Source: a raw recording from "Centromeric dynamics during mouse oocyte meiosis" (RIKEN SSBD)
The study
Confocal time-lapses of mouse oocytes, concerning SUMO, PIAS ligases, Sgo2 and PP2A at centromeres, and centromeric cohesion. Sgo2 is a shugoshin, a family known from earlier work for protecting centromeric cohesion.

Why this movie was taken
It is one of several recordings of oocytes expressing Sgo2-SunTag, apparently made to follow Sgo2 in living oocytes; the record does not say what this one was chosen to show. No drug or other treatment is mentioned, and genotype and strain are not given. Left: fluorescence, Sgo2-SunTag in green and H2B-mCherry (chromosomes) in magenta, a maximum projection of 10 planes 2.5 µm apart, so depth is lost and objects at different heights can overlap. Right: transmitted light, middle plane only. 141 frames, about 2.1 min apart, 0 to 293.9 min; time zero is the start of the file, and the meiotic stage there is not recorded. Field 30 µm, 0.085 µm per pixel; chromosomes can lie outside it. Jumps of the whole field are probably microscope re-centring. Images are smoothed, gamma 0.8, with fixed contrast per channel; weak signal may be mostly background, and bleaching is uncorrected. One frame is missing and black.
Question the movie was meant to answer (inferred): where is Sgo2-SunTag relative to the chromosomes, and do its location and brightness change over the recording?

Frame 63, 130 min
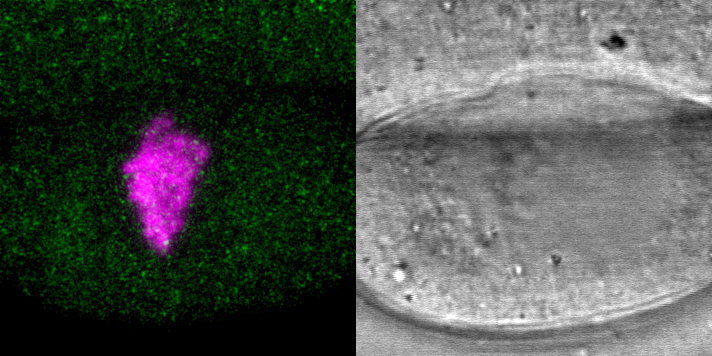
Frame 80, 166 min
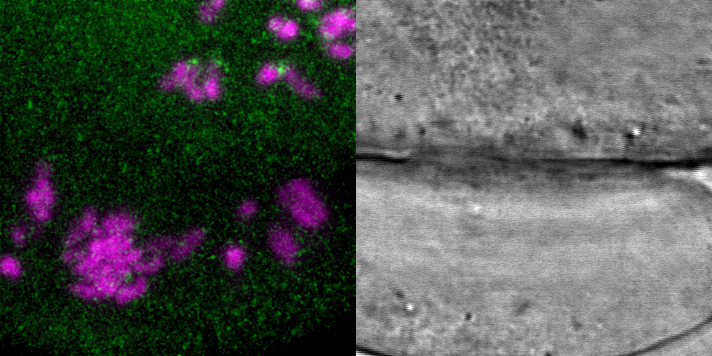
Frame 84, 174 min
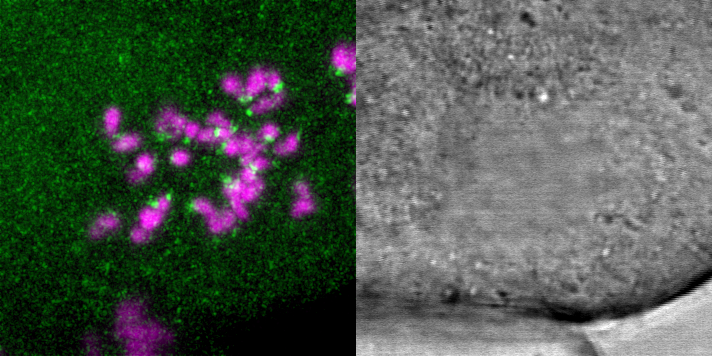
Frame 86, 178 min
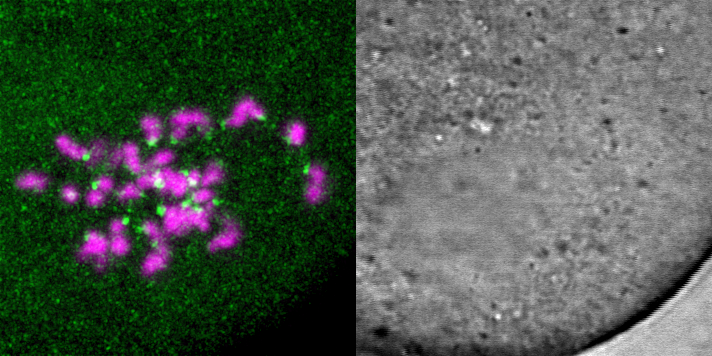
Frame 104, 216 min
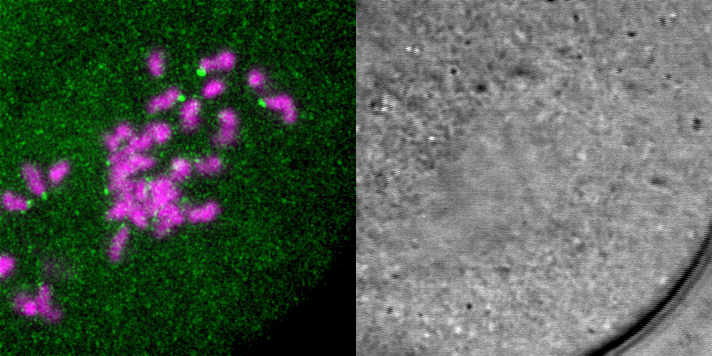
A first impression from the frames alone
Sister compartments differ in Sgo2: clear foci in the oocyte, few and weak in the polar body. Seen: at 164-168 min both sets are individualised and share the field, but bright foci sit on oocyte chromosomes while the polar-body chromosomes carry only occasional weak ones. Imaging both at once argues against bleaching. Inference: the small compartment may have too little Sgo2, Bub1 or Aurora activity, or translation to reload centromeres, so centromere protection could become unequal between the two products of meiosis I. Depth and the low cytoplasmic signal in the polar body remain confounders.

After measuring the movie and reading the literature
Tagged Sgo2 returns brightly only in the egg
In 2 of 2 mouse oocytes where both could be compared, a tagged form of the cohesion protector Sgo2 was bright on chromosomes kept in the egg after the first division and few and weak on the set discarded in the polar body.

The tests that would explain this finding cannot be run here: endogenous Sgo2, PP2A, kinase activity, free SunTag binder, full z-stacks and cohesion were not recorded in the files. What can be judged is the tagged reporter.

After meiosis I the oocyte keeps one chromosome set and discards its sister in the polar body. In 2 of 2 oocytes with both in view, Sgo2-SunTag foci are bright on the kept set and few and weak on the discarded one. In L14, frames 79-84, objects exceed a same-compartment null by a median 92 in the oocyte and about zero in the polar body; in L24 by 97 and 3. The oocyte is higher in 6 of 6 and 13 of 13 frames. L18 and L10 each show one compartment and cannot test it.

Not everything agrees. In L24 frame 62 most polar-body objects (71%) carry a weak signal; some bright polar-body objects do in L14; dim oocyte objects in L24 lose half of theirs. Brightness therefore matters, yet H2B-matched objects differ, 58 against 0.3 and 96 against 2.

Could processing have produced it? The maximum projection raises the background where the cell is thicker, 2.5 µm steps can miss foci, and clipped blacks can hide faint ones, so 'about zero' is not absence. Clipping at the top would understate the oocyte. These could exaggerate the contrast but are unlikely to create it in both movies. Bleaching is unlikely: in L24 the oocyte set was followed first and still reloaded.

The sets are alike in anaphase. Later the oocyte set regains and keeps foci in L24 and L10; in L14 its onset is out of view. Faint polar-body foci rise and fade clearly in 1 of 3 polar bodies (L18), modestly in L14, and as a hint in L24. Exceptions in L14 and falling H2B there keep this provisional.

The nearest paper opened, PMC12017502, shows that exogenous SGO2 is degraded in anaphase I. What remains is the comparison between sister compartments afterwards. Limited Sgo2 supply in a small cell is my preferred cause, about 40%; scarce GFP binder, a lost Bub1/Mps1 docking signal and polar-body decline remain open. The first reader's inference of unequal centromere protection is untested.

Ten searches and seven keyword readings found no such comparison, but the probable source, Ding et al. 2018, could not be read, so its Figure S2A may already show it. With two paired oocytes, one injected tag and an ordinary dilution account, interest is moderate.

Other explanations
1. SunTag limit (about 20%): too little free GFP binder in the polar body, so Sgo2 loads but stays dark. For: green cytoplasm about half. Against: unbound-looking green remains there, which is weak evidence. Needs endogenous staining; cannot be run.

2. Lost docking signal (about 20%): Bub1/Mps1 activity, which Sgo2 localisation needs (PMC5612927 abstract), falls in the polar body. For: fading of faint foci in L18 while cytoplasmic green changes little (about 27 to 24) and H2B stays 91-99 from frame 96 on. Against: no kinase readout.

3. Polar-body decline (about 15%): For: a clumped mass in L24. Against: L14 chromosomes are individualised when foci are weak. Overlaps with 2.

4. Depth, clipping, bleaching or segmentation alone (about 5%). Depth: focus excess rises with H2B brightness, so it contributes; but matched objects differ in both movies. Against depth in L14, the field had followed the polar body from frame 26 to 78, although z tracking is not recorded. Bleaching: the polar body was the longer-exposed set in L14, but in L24 the oocyte set was followed first (frames 9-52) and still reloaded. Noise: the same method finds the visible oocyte foci.

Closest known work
Nearest paper opened: PMC12017502 (keyword passages). Same: exogenous SGO2 in mouse oocytes is lost in anaphase I, through the APC/C. Left as new: comparison of the two sister sets afterwards, bright in the egg and weak in the polar body.

PMC12436617 (opened by keyword): suggests maintenance at the MI-MII transition may rest on very low Sgo2 or on SUMO; no polar-body chromosome comparison in passages read.
PMC5612927 (opened by keyword; abstract): Sgo2 localisation needs Bub1 and Mps1; polar body only a timing mark in passages read.
PMC8629431 (opened by keyword; abstract): pericentromeric protection depends on the spindle-chromosome complex, not the cytoplasm. This sits awkwardly with a purely cytoplasmic account, though it did not compare polar-body Sgo2 in passages read.
PMC8013787 and PMC7617652 (opened by keyword): polar body used for staging in passages read.
PMC3179692 (not opened; abstract): polar bodies 'designed for apoptosis'.
Ding et al. 2018: not accessible.

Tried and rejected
Peak/background ratio: same direction (4.87 vs 2.86; 4.87 vs 3.45) but weak and distorted by clipped blacks. Relaxed spot threshold (DoG>25) also finds cytoplasmic noise; stricter DoG>50 added. 

Transient polar-body reload, reported with its exceptions. L14: 12-15 spots per 10^4 px in most of the sampled frames 62-71, but 8.9 and 10.7 at frames 68 and 70, and earlier frames 26 and 40 already gave 10.8 and 11.6 (cytoplasm 7.8 and 5.7); H2B also falls from 127 to 73 across frames 65-76, so part of the fading may be focus or spreading. L18: 12-17 vs 6-9 at frames 82-96, back to 3-8 by frame 100. L24: 14.0 vs 5.1 at frame 62, but 4.9 vs 7.4 at frame 60.

My earlier wording that polar body and oocyte reload at the same time, and that the pattern is a failed reload in general, is withdrawn. Cohesion could not be scored in these projections.

